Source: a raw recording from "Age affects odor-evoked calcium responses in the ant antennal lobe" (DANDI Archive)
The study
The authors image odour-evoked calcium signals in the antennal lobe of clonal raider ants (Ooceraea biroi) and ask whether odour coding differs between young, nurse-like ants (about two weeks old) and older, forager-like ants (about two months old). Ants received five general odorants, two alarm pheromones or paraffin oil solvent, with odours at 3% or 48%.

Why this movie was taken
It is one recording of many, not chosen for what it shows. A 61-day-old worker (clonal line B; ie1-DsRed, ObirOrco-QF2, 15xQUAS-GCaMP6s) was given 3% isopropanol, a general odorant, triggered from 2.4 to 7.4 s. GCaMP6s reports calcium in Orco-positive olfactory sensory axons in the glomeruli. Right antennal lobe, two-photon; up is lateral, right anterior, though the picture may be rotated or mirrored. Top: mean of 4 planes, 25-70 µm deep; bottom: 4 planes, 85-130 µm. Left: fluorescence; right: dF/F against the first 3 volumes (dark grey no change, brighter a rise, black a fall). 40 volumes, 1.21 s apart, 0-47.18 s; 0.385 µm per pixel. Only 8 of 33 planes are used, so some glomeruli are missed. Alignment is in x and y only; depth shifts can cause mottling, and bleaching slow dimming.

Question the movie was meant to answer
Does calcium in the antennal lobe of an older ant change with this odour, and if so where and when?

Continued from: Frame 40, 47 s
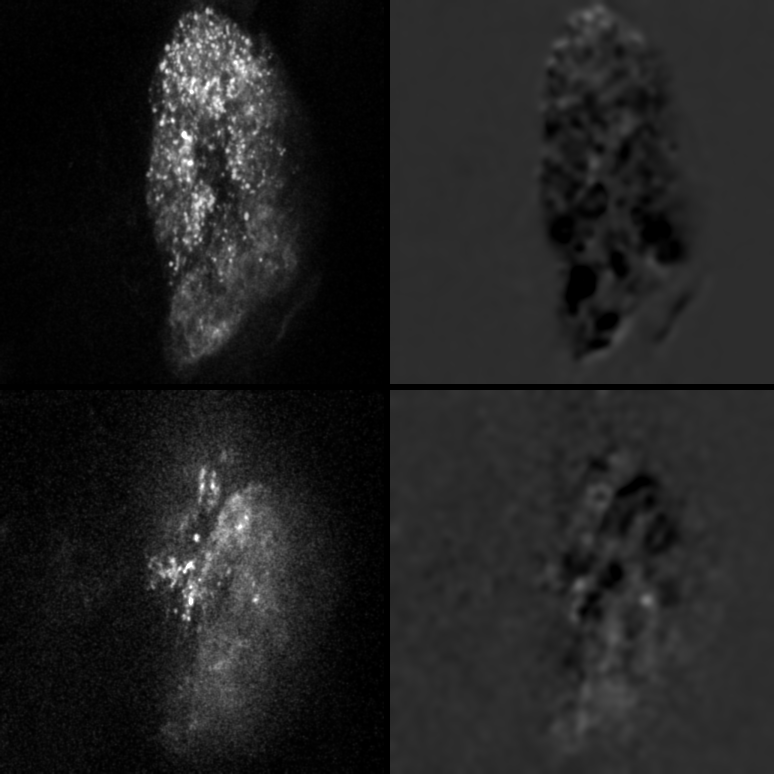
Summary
Olfactory sensory axons carry odour signals from the antenna into antennal lobe glomeruli, where spikes open calcium channels in their terminals; GCaMP6s reports that calcium. At rest (0 s) this older ant's lobe shows densely punctate terminals around a dim core, with bright axon streaks deeper. One deep cluster of streaks is already about 10% up in the volume of odour onset, reaches 23-26% at 4-5 s, and mostly fades by 7 s, before the odour command ends. It rises again at 8, 11, 15, 18-19, 23, 30, 33-35 and 40 s. Each main rise comes with changes in the neighbouring axons, and the way the rest of the lobe shifts later predicts much of its early rise too, so brain movement probably carries these axons through the scanned depths. A small shallow punctum near the narrow end behaves differently: it jumps to about 33% at 7 s and fades over the next 10 s. A small deep spot appears at 6 s but is lost at 16 s and later returns. In the shallow lobe, a flank patch darkens from 4 s and a narrow-end patch from 17 s; both vary but are dark at 47 s. Depth drift and bleaching are the likelier causes, but lower terminal calcium remains possible.

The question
The movie answers only partly. No whole glomerulus shows a convincing calcium rise tied to 3% isopropanol in the sampled planes. The best-timed rise is the shallow narrow-end punctum at 7 s, late in the odour. It is the largest clean step in the recording and is not explained by how the rest of the lobe moves, but it is only about 5 µm wide and a varicosity coming into focus could look the same. The deep cluster at 4-5 s is timed like a response, but its equal rises at 19, 30 and 35 s argue against one. Its speed does not decide the matter: GCaMP6s decays with a time constant near 0.7 s in mouse sensory neurons (PMC5898788), short enough for most of these falls. The flank's fall begins at 4 s, so inhibition there is not excluded, but it outlasts the odour by 40 s amid displacement. Similar compact shallow falls build up in three other ants of this dataset given other odours, so they are not particular to isopropanol. One trial with motion, a three-volume baseline and unused planes cannot show that this ant fails to respond, and without a matched young ant it says nothing about age.

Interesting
1. The shallow narrow-end punctum rises in one volume at 7 s and declines slowly, out of step with the deep cluster. It could be a few isopropanol-driven terminals; low confidence, because it is small, flickers as it fades and was seen once. For comparison, an older ant given 48% 4-methyl-3-heptanone shows a deep patch that climbs to over 30% by 7-8 s and stays there for more than 10 s. Repeated trials with solvent controls, and a calcium-insensitive marker in the same axons, would test it.

2. One small deep spot is raised from 6 to 15 s and again to 47 s in the same place, although it was lost around 16 s. It could be a few active terminals or a varicosity moving through view; low confidence. Fast imaging of that depth, with the same marker, would separate these.

3. The deep cluster's repeated rises suggest body-driven brain movement, perhaps haemolymph pumping or muscle activity. I am fairly confident of movement, but not of its source; volumes 1.21 s apart may hide a rhythm. Several shallow falls are compact and rounded like glomeruli, and could instead be lost resting calcium. Fast full-depth imaging with simultaneous video of the body, or muscle paralysis, would test both.

